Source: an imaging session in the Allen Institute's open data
# Cells that answer a picture after it has gone: the upper layers of visual cortex in a running mouse

A picture flashes for a quarter of a second, and the screen returns to grey. In this patch of mouse primary visual cortex, nearly half of the excitatory cells that strongly prefer a particular picture fire hardest after it has vanished. Some wait until the next flash is almost due. The picture's identity passes from early cells to late cells across the blank interval.

That looks like a memory, and the mouse needs one, because its job is to report when the picture changes. Yet the latest-firing cells lose two-thirds of their response when the animal stands still, and most cannot bridge a longer blank. A second candidate for the memory lies in the early cells, which respond less to a picture they have just seen. Much of their weakening wears off over a longer blank, after which the mouse also makes more mistakes.

## The circuit and the experiment

Layer 2/3 of primary visual cortex (V1) receives visual signals mainly through layer 4 and sends its output to higher visual areas. Its excitatory cells fire sparsely and are held in check by several kinds of inhibitory neuron. Among these, VIP cells inhibit somatostatin cells, and can thereby release excitatory cells from inhibition.

The recording comes from one plane, 175 micrometres deep, in a four-month-old male mouse. It holds 584 excitatory cells, not counting 20 probable duplicates. The cells made GCaMP6s, a calcium indicator that brightens quickly when a cell fires and fades over a second or more. A rise in fluorescence therefore marks firing, while a lingering glow need not. Response sizes below are given after removing the background signal from surrounding axons and dendrites.

For an hour, one of eight natural pictures flashed for 250 ms every 750 ms, repeating until another replaced it. A lick within about 750 ms of a change earned water, while a premature lick delayed the change. About 4% of flashes were omitted. Five minutes of grey screen came before and after the task, and ten showings of a 30-second film ended the session. The mouse knew the pictures from 21 earlier sessions, and it was moving on its running disc for 84% of the task hour.

All measurements here come from this one session. Findings from other work are attributed, and proposed mechanisms are untested.

## 1. Three groups of cells carry a picture across the blank

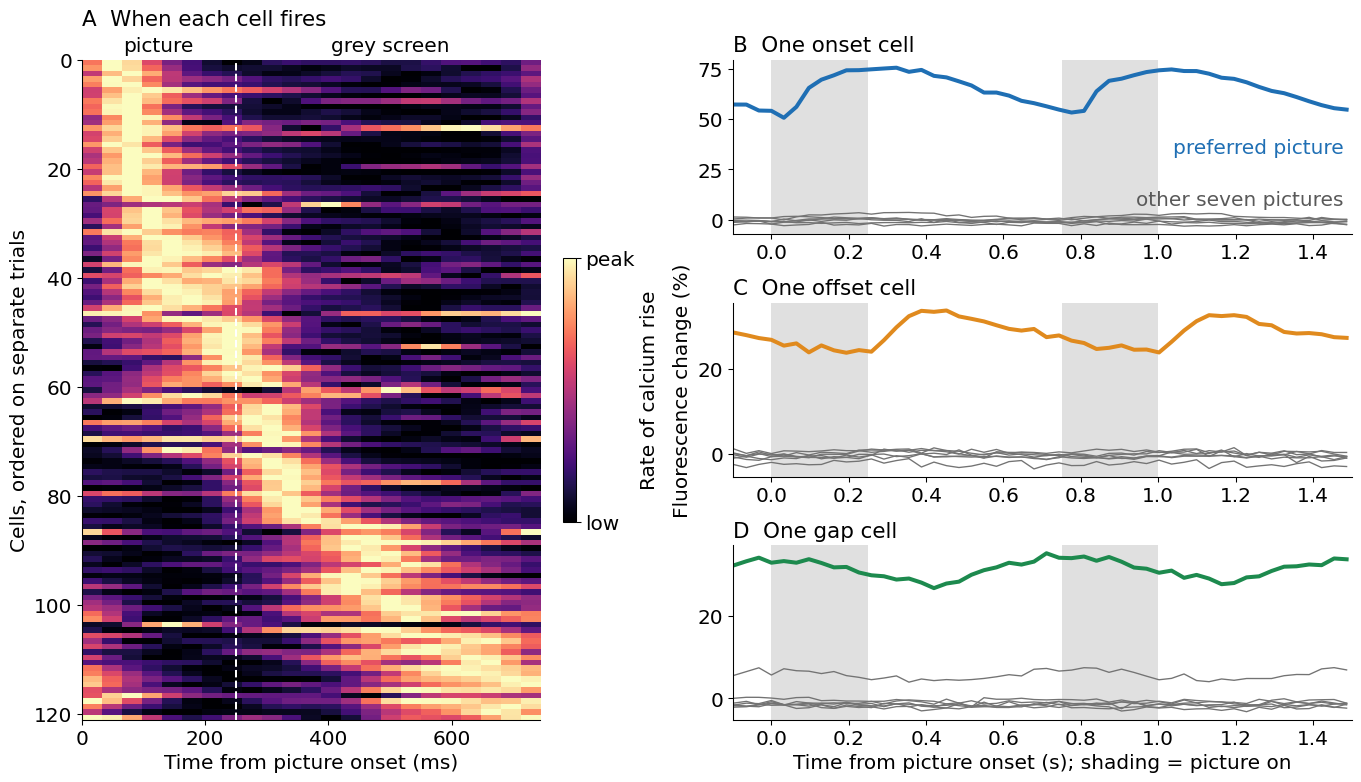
*Figure 1. A: timing of the 121 picture-selective cells during repeats of their preferred picture. B–D: three examples. The coloured traces stay high because calcium accumulates over flashes; the upstrokes show when each cell fires.*

The familiar pictures drove few cells strongly. Only 121 (21%) reliably brightened by at least 5% more for their best picture than for a typical one, and none did so when picture labels were shuffled. Each picture drove 11 to 30 cells. Twelve cells supplied about half of all detected activity, while the median cell gave one detectable calcium event every two minutes. The population identified the picture on 97% of single first flashes, and the selective cells alone on 94%. The remaining cells together still scored 88%, through weak preferences or leftover background signal. Nearest neighbours shared a preference little more often than chance (17% against 13%).

The selective cells divided up time as well as pictures. Sixty-four **onset cells** rose fastest during the picture, typically 110 ms after it appeared. Twenty-one **offset cells** rose just after it disappeared, at about 310 ms. Thirty-six **gap cells** rose deep in the grey interval, typically at 530 ms, and fell while the picture was on. The groups are convenient divisions of a continuous sequence, but each cell kept its place: 93% had the same timing, to within 100 ms, in separate halves of the trials.

Gap cells were particular about what had come before. Every picture had at least one, and about two-thirds responded less than half as much to their second-best picture as to their best. A grey screen alone was mostly insufficient, since 26 were nearly silent through the long grey periods. Calcium events across the population in the last 230 ms of the blank identified the preceding picture 70% of the time, against 89% during the picture and 12.5% by chance. Slow fading of the indicator may flatter that score, but it cannot make a gap cell brighten a quarter of a second after the screen goes blank.

A plausible mechanism is rebound. A picture may suppress certain cells, or adapt part of their visual input, so that they fire when it is withdrawn, rather like an afterimage. Delayed, orientation-selective responses to brief flashes occur in V1 of untrained mice (Funayama et al., 2015), so late firing need not be learned. In that study, however, the late field potential was not evident for flashes longer than 200 ms, and the two phenomena may differ.

## 2. Onset cells weaken with repetition, and recover quickly

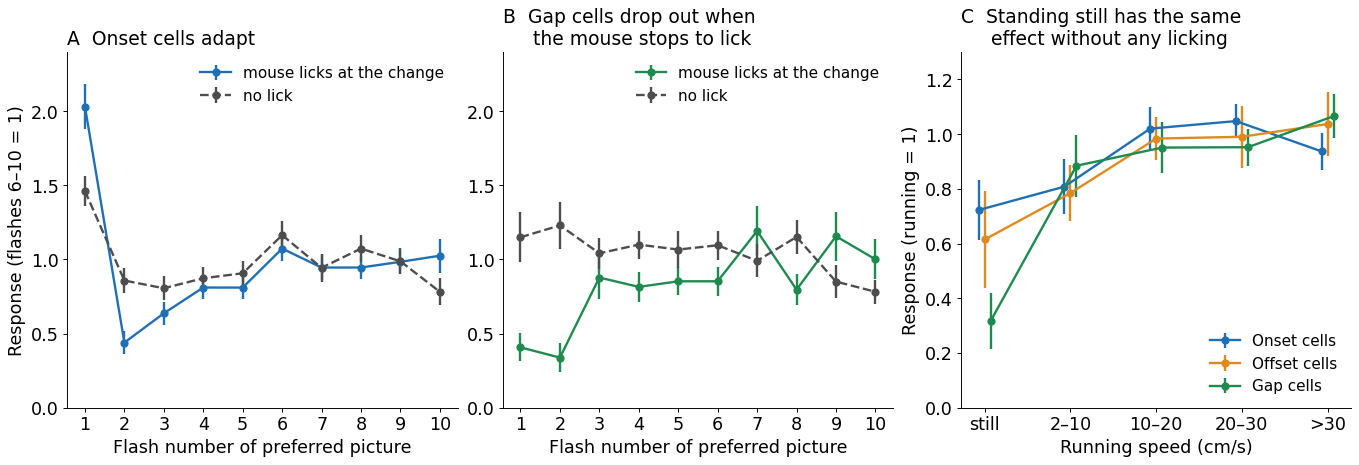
*Figure 2. A, B: response to each successive flash after a change, allowing for calcium left from earlier flashes. C: responses at different average running speeds, at least two seconds from any lick; the 2–10 cm/s points are mostly starts and stops. Bars show standard errors across cells.*

Onset cells answered the first flash of their picture most strongly (Figure 2A). The second flash drew about 40% of that response, and flashes six to ten drew 56% (95% interval, 48–67%). The response then held near that level for more than twenty flashes. Part of the drop went with the mouse's own reaction to the change. When it did not lick, the second response was 59% of the first and the later ones 68%. Offset cells showed little lasting decline, settling at 93%. The onset cells' weakening was less clear in discrete calcium events, which come mostly from a few very active cells: these fell only to about 80%, and not at all when the mouse did not lick.

One missing flash undid much of the weakening. After an omission had stretched the blank from 0.5 to 1.25 seconds, onset cells responded 1.55 times as strongly as to an ordinary repeat, reaching 88% of their response to a real change. The whole population's mean fluorescence rose by 0.13% for a repeat, 0.45% for a change and 0.38% for the old picture returning after an omission. Its calcium events recovered far less, being 3.3 times as frequent for a change as for a repeat but only 1.4 times after an omission. Which of the other seven pictures preceded a change made no detectable difference, although each pairing occurred only a few times.

To these cells, an old picture after a pause therefore looks partly like a new one. The mouse also confused the two. It licked within 1.1 seconds of 28 of 93 such flashes (30%), against 15% of ordinary repeats matched for time in the session and time since the last lick. The empty slot itself drew almost no licks, so some of the extra ones were probably just postponed. Counted from the start of the empty slot, the excess was smaller but remained, at 31% against 22%.

A likely mechanism is short-term depression of the inputs that a picture uses. A new picture would find rested synapses, and so would an old one after a long enough wait. Hu et al. (2021) found that a network with depressing synapses matched the neural activity and errors of mice in this task better than a recurrent network did. This session is consistent with that account, though it cannot show where the weakening arises or that these cells caused the licks.

## 3. Gap cells depend on running

Gap cells at first seem to do the opposite of adapting. After changes that the mouse answered, their response grew about 2.5-fold from the first flash to flashes six to ten. V1 does contain cells that sensitize during stimulation (Heintz et al., 2022), and these could easily be mistaken for them.

On average the growth disappeared when the mouse let a change pass (Figure 2B). Gap cells then responded fully from the first flash, and later responses were 84% of the first (interval, 66–116%). Their calcium events still roughly doubled, largely in a few very active cells that may truly sensitize. For most, the apparent build-up was recovery from an interruption. When the mouse stopped to lick, gap cells gave only 32% of the response they otherwise gave to the first two flashes.

Stopping was enough, without licks or water (Figure 2C). Over some 200 flashes when the mouse stood still, gap cells kept 32% of their running response, and 32 of the 36 were weaker. Offset cells kept 61% and onset cells 72%. Slow drift does not explain it, because still and running flashes within a single run of the same picture differed almost as much. Pupil size and eye position had no detectable effect beyond that of running.

What mattered was movement during the blank. When the mouse stood through the picture and set off just afterwards, gap cells responded in full. When it ran during the picture and then halted, they gave only about 40%. Above 10 cm/s, faster running added little.

The late part of the picture's representation is thus the part most dependent on the animal's state. One guess is that onset cells receive enough direct visual drive to fire in any state, whereas a weak rebound reaches threshold only when running lifts inhibition. VIP cells are a candidate, because with familiar pictures they too become active between flashes (Garrett et al., 2020). No inhibitory cells were recorded here, and simple disinhibition is known to be an incomplete account of running effects during vision (Dipoppa et al., 2018).

## 4. A missing flash releases a few cells that like grey

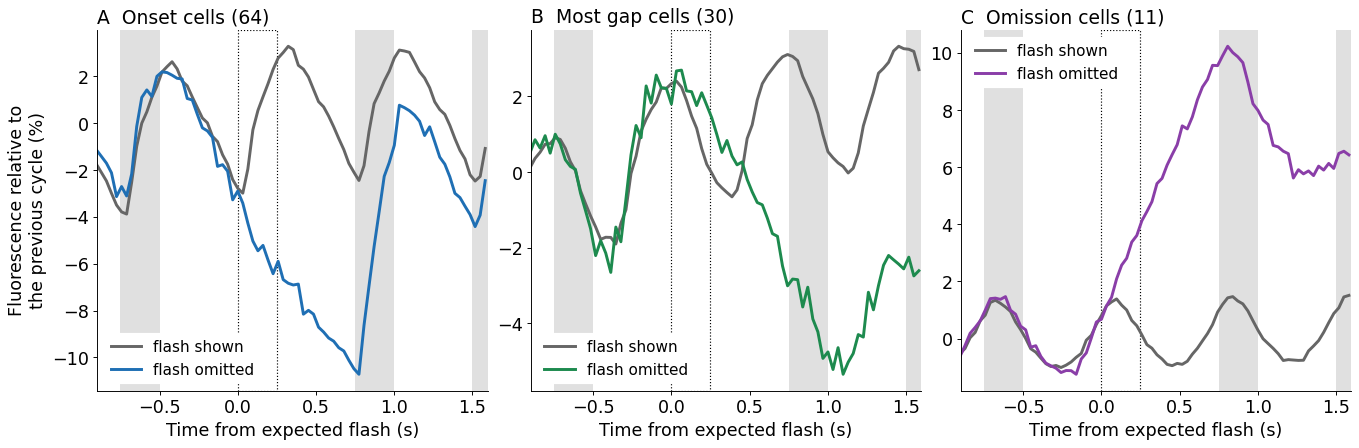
*Figure 3. Average responses around an omitted flash (dotted outline). A and B show each cell during its preferred picture; C includes all pictures. Vertical scales differ.*

Omissions test whether gap cells can hold a picture for longer than usual. Most could not. As a group, 30 of the 36 faded through the empty slot and skipped their next rise (Figure 3B). They retained 76% of their fluorescence, about the same as the 73% left when a different picture replaced their own. Each late response needed a fresh flash to launch it, which argues against both a self-sustaining memory and an internal rhythm that anticipates the next picture.

Eleven cells, 2% of the population, did brighten clearly during omissions, by 8% on average (Figure 3C). Six were the remaining gap cells and five had no strong picture preference. Their rise began about 150 ms before the flash was due, as it did in every ordinary cycle. It continued smoothly through the missing flash and ended just after the next picture arrived. In most of the eleven, its size did not detectably depend on which picture was missing.

These cells also favoured grey screens outside the task: eight ranked among the 15 most active cells during the long grey periods. They too depended on running. They rose by 10% over 128 omissions during running, and not at all over 23 omissions when the mouse stood still.

The simplest reading needs no surprise signal. These cells fire when a running mouse faces a blank screen, pictures interrupt them, and an omission postpones the interruption. Electrical recordings in the same task likewise show visual cortical firing that ramps through omissions without a break (Nitzan and Buzsáki, 2025).

## 5. The cells register changes that the mouse ignores

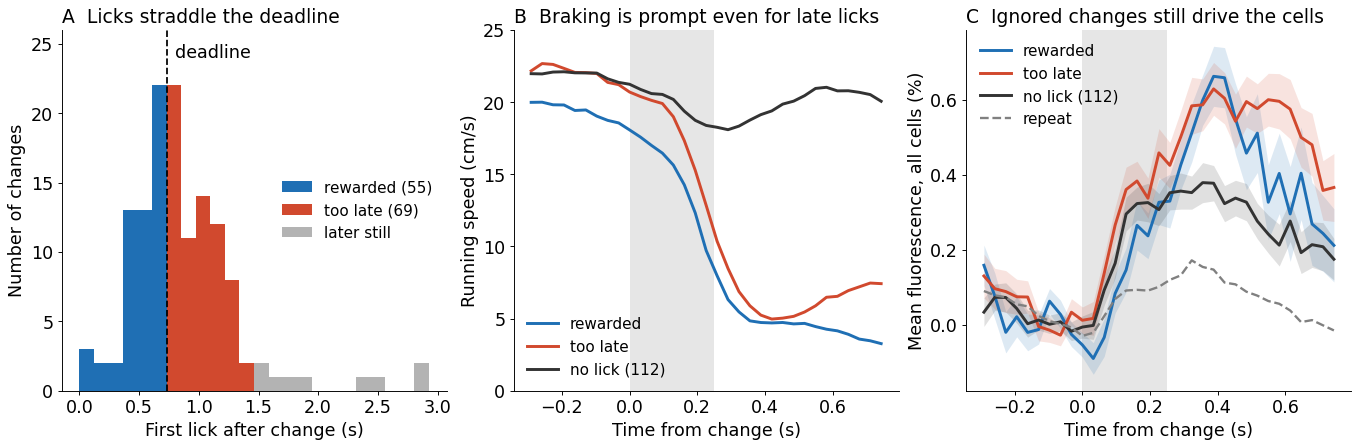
*Figure 4. A: first licks after a change. B, C: running speed and mean activity for the three main outcomes. Grey shading marks the picture; coloured bands show standard errors.*

By the task's scoring this mouse did badly, earning water on 55 of 247 changes (22%). On another 69 it licked after the deadline but within 1.5 seconds. Altogether it answered half of the changes within that time, against 24% of comparable repeats.

Its legs show that most late licks were reactions to the first flash. Running speed had halved by a median of 0.23 seconds on rewarded trials and 0.26 seconds on late ones, although the licks came at 0.53 and 0.98 seconds. About a third of the failures thus lay between braking and licking. On 112 other changes the mouse did not lick within three seconds, and it braked on only about a quarter of those it met while running.

The recorded cells distinguished the new picture equally well in all three cases. Their activity identified it on 96% of rewarded trials, 96% of late trials and 99% of ignored ones. The size of the first population response, 80–180 ms after the change, did not predict a lick. It ranked answered above ignored changes 48% of the time, where chance is 50%. Nor was this early response enlarged before mistaken licks to ordinary repeats. The gap cells' response to the old picture, just before a change, did not predict a lick either.

A difference appeared later. At 250–450 ms the population had risen by about 0.53% on answered changes and 0.37% on ignored ones. Over their whole first response, onset cells were 39% stronger on answered changes. By then, however, the mouse was braking and the brain was shifting under the microscope. The population difference was no longer reliable once brain and eye movement were taken into account. Feedback related to the decision is possible but not established.

This patch of V1 therefore signalled the new picture whether or not the mouse responded. Motivation probably explains many lapses, since the mouse answered 86% of changes in the first quarter of an hour and 26% in the third. The picture mattered too. Answers ranged from 22% to 77% across the eight, with no clear relation to how strongly each drove these cells, so some changes may have been harder to notice for reasons that lie outside this patch.

## 6. Many quiet cells wake for a film

About half of the cells that responded weakly in the task could be driven strongly by something else. The closing film reliably drove 310 cells (53%) by at least 5%, and 249 of them had not been selective for any task picture. A film offers more things to respond to, but eight evenly spaced moments from it still recruited 172 to 201 cells, against 121 for the eight pictures. Its first appearance after five minutes of grey raised 61 cells by more than 10%. The same opening frames on later loops raised 6 to 24.

Familiar pictures are known to recruit fewer excitatory cells than novel ones (Garrett et al., 2020), and long training may have thinned the response here. The film also moves and contains different features, and the mouse watched it with a wider pupil, so this session cannot single out familiarity.

The last minute went against any simple rule that more running means more activity. The mouse nearly stopped, averaging 2.5 cm/s, yet calcium events became about three times as frequent as in the middle showings. Activity came in bursts, many of them alongside brief steps and large eye movements, and it followed the film less faithfully. Its correlation with the usual response pattern fell from 0.68–0.83 to 0.44–0.58.

Across the session, starting to move raised mean fluorescence by only 0.13% on a grey screen, but by 0.45% during the task and 0.77% during the earlier film showings. Movement seems mainly to amplify visual input or, by shifting the eyes, to refresh it. Repeated starts and gaze shifts may explain the final bursts, but this was a single episode.

## What this circuit appears to do

These layer 2/3 cells hold two traces of the picture just seen. One is active: a short, picture-specific echo in the gap cells, which needs a new flash each cycle and is strong only while the mouse moves. The other is silent: a reduced response in onset cells, which makes a new picture stand out and has partly worn off after a blank of 1.25 seconds. The mouse's extra licks after omissions fit the silent trace, but do not rule out the echo, which also fades over a long blank. Whether any downstream area uses either remains open. Suppressing V1 only during the grey interval would be one way to test the echo.

